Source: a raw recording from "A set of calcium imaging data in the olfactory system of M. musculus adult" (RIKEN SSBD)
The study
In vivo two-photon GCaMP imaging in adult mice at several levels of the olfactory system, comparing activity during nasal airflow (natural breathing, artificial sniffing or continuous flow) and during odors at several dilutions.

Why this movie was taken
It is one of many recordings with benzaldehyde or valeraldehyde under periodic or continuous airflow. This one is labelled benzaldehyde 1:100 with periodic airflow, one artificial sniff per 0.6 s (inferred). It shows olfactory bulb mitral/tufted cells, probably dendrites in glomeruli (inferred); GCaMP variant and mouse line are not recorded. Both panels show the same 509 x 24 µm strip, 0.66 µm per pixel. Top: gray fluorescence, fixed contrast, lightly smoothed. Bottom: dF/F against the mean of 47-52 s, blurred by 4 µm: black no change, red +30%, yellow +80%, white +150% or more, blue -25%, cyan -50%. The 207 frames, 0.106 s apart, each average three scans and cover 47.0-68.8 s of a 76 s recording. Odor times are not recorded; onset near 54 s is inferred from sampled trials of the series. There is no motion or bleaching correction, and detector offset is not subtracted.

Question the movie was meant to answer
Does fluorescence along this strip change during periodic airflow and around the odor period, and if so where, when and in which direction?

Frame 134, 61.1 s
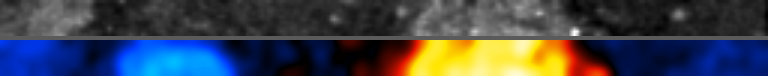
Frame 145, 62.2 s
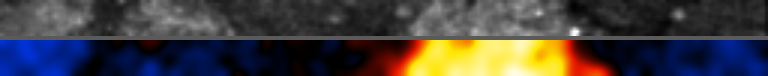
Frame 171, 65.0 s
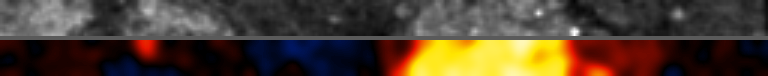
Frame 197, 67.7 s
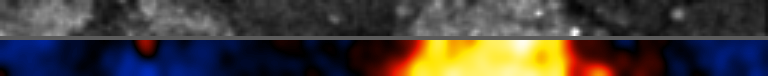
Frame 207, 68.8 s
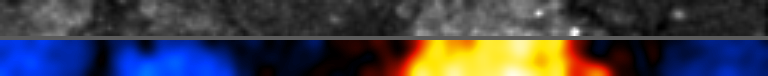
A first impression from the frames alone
After odor, the inner glomerulus peaks nearly in antiphase with the outer one. Notes: before odor the inner glomerulus trails the outer by less than 0.1 s; from about 62.2 to 67.6 s it trails by about 0.36–0.38 s of a 0.60 s cycle. The outer rhythm appears to keep its schedule, and the farther middle glomerulus's small ripple shares the late phase. The nearer middle glomerulus, lying between them, lacks this ripple, which argues against scattered light. Inference: this could be a sign reversal rather than a delay. A glomerulus with restored tonic activity may be inhibited at each sniff and recover between sniffs. Early inhibition with late escape, a different set of cells (tufted versus mitral), or late-phase residual odor could do the same.

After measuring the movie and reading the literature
After an odor, one glomerulus flips its sniff timing
In one recording from a mouse olfactory bulb with regular artificial sniffs, one glomerulus pulsed with each sniff before a benzaldehyde odor, faded during it, and for about twelve sniffs afterwards pulsed roughly half a cycle out of step with its neighbour and with its own earlier rhythm.

One trial supports this finding, and the mechanism is untested: no nasal pressure, no second sniff period, no measure of inhibition or input, and no replicate of the condition.

Mitral/tufted dendrites in many glomeruli pulse with airflow alone. Here a sniff arrives every 0.598 s (sniff inferred). Before benzaldehyde the inner bright glomerulus trails the outer by 0.06-0.08 s. During odor it flares, then fades to about a third of its brightness. From about 61.4 s it returns with pulses 0.31-0.38 s after the outer peak, about half a cycle.

That shift is real. The outer rhythm keeps its absolute phase, and a second reference on the right gives the same answer. Twelve pre-odor and twelve post-odor peaks do not overlap in lag. Of 243 inner pixels, 99.6% shift together, while outer pixels stay. Dropping half the frames leaves it at 0.36 s, and the old ripple on the new slow envelope gives only 0.06 s. The far-middle glomerulus, on a plateau five times its baseline, has a small late ripple too. Three of six regions keep their timing. The near-middle one is weak, but it is not silent as first reported: at 61.4-65 s it has a faint late ripple.

In the other movies, 2 of 2 valeraldehyde trials stay in phase, but that odor does not silence the inner glomerulus, so the state is not matched. In 2 of 2 continuous-flow trials the far-middle plateau persists without a ripple above noise. There, during odor, the steadily active outer glomerulus is darkened and oscillates opposite to the odor-driven ones (correlation about -0.85).

The best reading (about 45%, inference) is that after odor each sniff suppresses ongoing activity, which recovers between sniffs. In its favour, the ripple is smallest as the phase changes and fades out later at constant phase. Four results weigh against a simple rule: in this same movie the outer glomerulus is darkened by odor but stays in phase (+0.96); the dark near-middle glomerulus has a late ripple; the inner mean was similar when it was in phase; and the late pulse rises fast and decays slowly, like a delayed burst. Residual odor between sniffs also remains possible.

Suppression by clean-air inhalation is known in single cells (PMC6597857). What is left as new is one glomerulus changing from in-phase to antiphase after an odor. I did not find it in the papers opened, but the likely source paper could not be read and may show it.

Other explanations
1. Late excitation or delayed burst (mitral long latency, post-inhibitory rebound, external tufted bursting), about 28%. For: fast rise and slow decay, creeping lag, peaks of 126 above the pre-odor 93. Against: far-middle shares the phase with a different history; the ripple vanishes at constant lag. Not excluded.
2. Residual benzaldehyde acting between sniffs and cleared by clean-air pulses, about 15%. For: clearance and clean-air removal of internal odor are discussed in PMC6597857; near-middle, the strongest benzaldehyde responder, has a small late ripple at 61.4-65 s that then weakens. Against: that ripple is 1-3 units against about 40 during odor, while inner, suppressed by odor, has 20; far-middle plateau survives continuous flow.
3. Different cells (tufted before, mitral after) in one glomerulus, about 8%. Against: pre and post ripple maps coincide (amplitude correlation 0.84, complex coherence 0.97), but mixed dendrites could look alike at this resolution.
4. Artefact, about 2%. Motion, clock shift, slow envelope, frame averaging and period error tested. Scatter cannot make an inner ripple larger than before, but it may contribute to the tiny near-middle one.
Remaining about 2%: unlisted causes.

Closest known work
NEAREST, PMC6597857 (opened, passages): artificial inhalation with calcium imaging; phasic suppression at each clean-air inhalation in 21 of 231 superficial tufted and 2 of 89 mitral cells, with detection dependent on baseline activity. Same: clean-air sniff suppresses ongoing activity. Left as new: one glomerulus changing from in-phase to antiphase across an odor, seen in 1 trial.
PMC3432043 (opened, passages): in rat mitral/tufted cells the type of respiration oscillation depends on membrane potential. Similar state dependence; differs by current injection and no odor aftermath.
PMC7378796 (opened, passages): respiration locking and odor-evoked phase shift in putative mitral cells; not after odor.
PMC8059884 (opened, passages): suppressive calcium responses nearly always come with suppressed glutamate input, favouring withdrawn excitation.
PMC4254087 (opened, passages): long bursts and silent periods in rat mitral cells, resembling the far-middle plateau only loosely.
PMC3610170, PMC5179112, PMC4672005, PMC13116878: passages opened, no post-odor antiphase found in them.
PMC3761593: tried, not in the open collection.

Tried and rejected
- First fits used a 0.603 s period and made the outer glomerulus seem to drift; with 0.598 s the drift vanished.
- Could projection, averaging or excerpting produce it? Every-second-frame fits give 0.36 s both ways, and adding the pre-odor ripple to the post-odor envelope gives 0.06 s. A 24 µm strip samples only part of each glomerulus, so other depths or parts are unknown. Raw 28 Hz scans were not available.
- Motion and saturation rejected.
- 'Near-middle is silent, so scatter is excluded' dropped: it has a weak late ripple early on.
- 'Suppressed plus active always gives antiphase' dropped: outer during odor in this movie is in phase.
- 'Any odor does this': not so in 2 of 2 valeraldehyde trials, but their state differs. One weak far-middle window in trial 126 (61.4 s, 1.0 unit, 4 se) read +0.44 s; over the full post-odor window its lag is +0.08 s.
- Deconvolution with 0.2 s decay did not separate a dip from a burst.

